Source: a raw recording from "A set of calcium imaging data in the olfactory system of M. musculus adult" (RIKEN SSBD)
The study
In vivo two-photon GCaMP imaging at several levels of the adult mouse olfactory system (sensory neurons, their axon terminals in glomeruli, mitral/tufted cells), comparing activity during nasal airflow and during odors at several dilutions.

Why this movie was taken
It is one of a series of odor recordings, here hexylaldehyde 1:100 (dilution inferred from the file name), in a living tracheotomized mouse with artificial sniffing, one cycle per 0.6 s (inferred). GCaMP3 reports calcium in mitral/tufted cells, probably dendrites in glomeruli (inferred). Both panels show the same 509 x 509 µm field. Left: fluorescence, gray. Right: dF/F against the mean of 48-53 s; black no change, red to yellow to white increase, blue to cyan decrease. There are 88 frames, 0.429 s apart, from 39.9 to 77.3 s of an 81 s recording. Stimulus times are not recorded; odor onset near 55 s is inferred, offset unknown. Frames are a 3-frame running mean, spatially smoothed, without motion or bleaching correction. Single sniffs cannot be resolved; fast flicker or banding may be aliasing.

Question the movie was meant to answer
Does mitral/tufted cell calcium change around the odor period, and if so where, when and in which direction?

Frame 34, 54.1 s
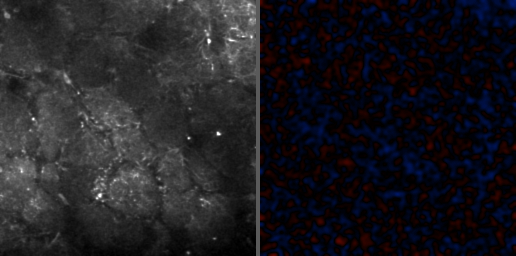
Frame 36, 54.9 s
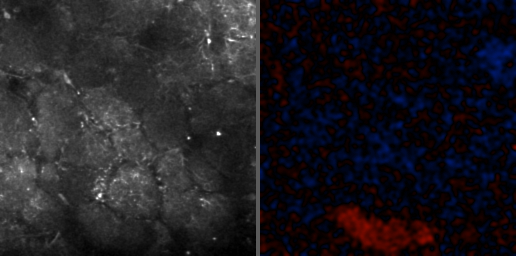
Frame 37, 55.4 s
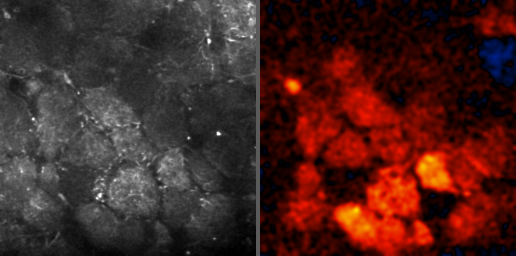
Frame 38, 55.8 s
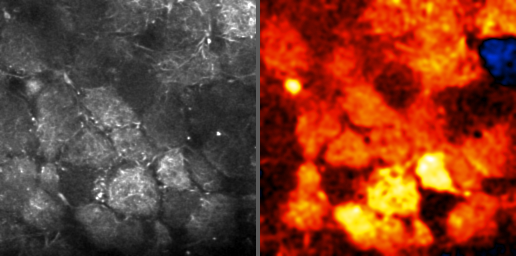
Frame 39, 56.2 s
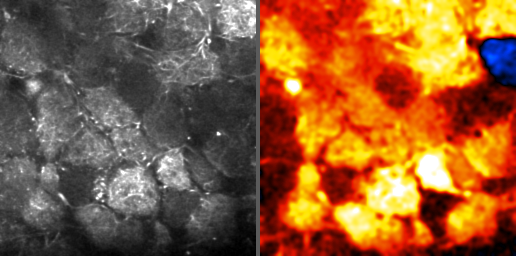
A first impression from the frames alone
Suppression in the corner glomerulus appears before excitation in upper-field glomeruli on the same scan lines. At 54.9 s this glomerulus is already a compact low patch, and at 55.4 s it is clearly suppressed, while the upper left and strand-rich glomeruli at similar height are still near baseline and rise only at 55.8 s. Because these rows are scanned at nearly the same time, scan order does not explain the lead. Inhibition driven by those upper glomeruli would be expected to follow their excitation, so a direct fall in sensory drive (receptor antagonism, or a change in airflow when the odor valve opens) or very fast inhibition from elsewhere is attractive. The weakness is that the region was already fluctuating low at 54.1-54.5 s.

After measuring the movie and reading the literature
Early dip in one glomerulus did not repeat
One patch of the mouse smell centre went slightly quiet just before its neighbours lit up in one recording, but about half of that dip is sniff rhythm and slow drift, and neither of two repeats of the same odor shows a clear head start.

Not testable here: what causes the suppression. There are no air-only, receptor-input or fast-scan data and no breathing trace.

Hexylaldehyde suppresses the corner glomerulus by about a third in 3 of 3 trials. Whether it falls before same-row glomeruli rise is the question, and a clear lead appears in 1 of 3.

In the main movie the glomerulus is at -6.3, -8.5 and -9.1% at 54.5, 54.9 and 55.4 s, while the upper-left one is at 0.0, -0.2 and +11.1%. Two ordinary signals contribute. The baseline drifts down slowly, and the glomerulus ripples at 0.66 Hz, the beat expected when one sniff per 0.6 s is sampled every 0.429 s. The ripple is present in all three trials, and explains 58-74% of detrended baseline variance. Together drift and ripple explain about half the dip at frames 35 and 36; ripple alone explains about a quarter. The remaining -3.0 and -4.5% lies beyond any pre-odor residual (-2.2), and at frame 37 the ripple even points upward. So aliasing does not explain the main dip away.

Two facts limit its meaning. First, the leftover is already -3.1% at frame 34, when nearby corner neuropil and the tissue below were also at their lowest, though those neighbours had nearly recovered by frame 36. Second, it does not repeat. In trial 1 the leftover is -1.3 at frame 36 and -12.8 at frame 37, when the upper-left glomerulus is at +25. In trial 3 it is +2.5 and +0.6 at frames 36-37. Simulated leads of 1.5 frames were always detected, 1-frame leads in 42 and 84% of placements in trials 1 and 3, and half-frame leads mostly missed. A lead near 0.6 s is thus unlikely in the repeats; a shorter one is open.

Measurements against me: no-lead simulations matched the main onset in 0 of 300 runs, and the joint lag is -1 frame, although 8.7% of no-lead simulations reach it.

The three-frame averaging spreads each onset over neighbouring frames, and slow sampling aliases the ripple; both can create an apparent lead, but they do not account for the whole main dip.

The argument against inhibition is incomplete: in main and trial 1 lower glomeruli are excited late in raw frame 37, before the corner is scanned in raw 38. The nearest opened paper, PMC8059884, links M/T suppression to reduced glutamate input, and sniff-locked calcium is also published. The probable source paper could not be read. Nothing new is established; unaveraged fast scans with sniff phase would settle the short lead.

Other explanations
1. A short true lead (under about 0.4 s) by direct loss of receptor drive: about 15%. For: main. Against: trial 3; joint lag not significant. Light from brightening neighbours could hide an early fall, so a short lead is not excluded. No receptor test was possible.
2. Airflow change at valve opening: about 5%. Against: no dip in trial 3. Needs air-only trials.
3. Slow spontaneous or axial-focus dimming in main only: about 10% as sole cause. For: dip present by frame 34 and shared with neighbours. Against: neighbours nearly recover by frame 36 while S does not. Axial motion was not measurable.
4. Fast inhibition from earlier excited lower glomeruli: mechanism, not tested, compatible with the best explanation. Lower-field glomeruli rise late in raw frame 37 in main and trial 1, before S is scanned in raw 38; in trial 3 this order is not resolved. It cannot explain a dip at frames 34-35.

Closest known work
Nearest opened: PMC8059884 (passages), glutamate and calcium imaging in mouse M/T glomeruli; suppressive calcium responses nearly always come with suppressed glutamate. Same: suppressed M/T glomeruli and the proposed loss of drive. Differs: no suppression-versus-excitation lead in the passages read. Left as new here: nothing established, as the lead is in 1 of 3 trials.

- PMC6597857 (passages): artificial inhalation; inhalation-linked M/T suppression is rare, also follows clean air, and its detection depends on baseline activity. Latency is reported for excitation.
- PMC7378796 (passages): sniff-locking visible in GCaMP6f signals; no suppression lead in the passages.
- PMC13116878 (passages): glomerulus-specific basal activity, partly airflow-driven, allowing graded decreases to odor.
- PMC11908152 (passages): suppressed M/T glomeruli explained by intra- and interglomerular inhibition; cites Economo 2016, not opened.
- PMC7335155 (passages): antagonism in sensory neurons; inhibitory responses more easily detected in glomeruli than in cell bodies.

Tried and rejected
- My first reading, that the early patch is mainly an aliased sniff trough: rejected by a check, where ripple alone gives only about a quarter of the dip at frames 35-36. I had also named de-averaged raw frame 36 as -16.5%; that value is raw frame 35 (raw 36 is -10.9, raw 37 +1.8, raw 38 -18.5).
- De-averaging: useful for order but ill-conditioned near the ripple frequency; not relied on alone.
- Step fit without ripple: larger residuals than the ripple fit, wide onset range.
- Joint lag of -1.0 frame with a narrow formal interval: not accepted, since 8.7% of no-lead simulations reach it.
- Lateral motion and repeated frames: not seen.

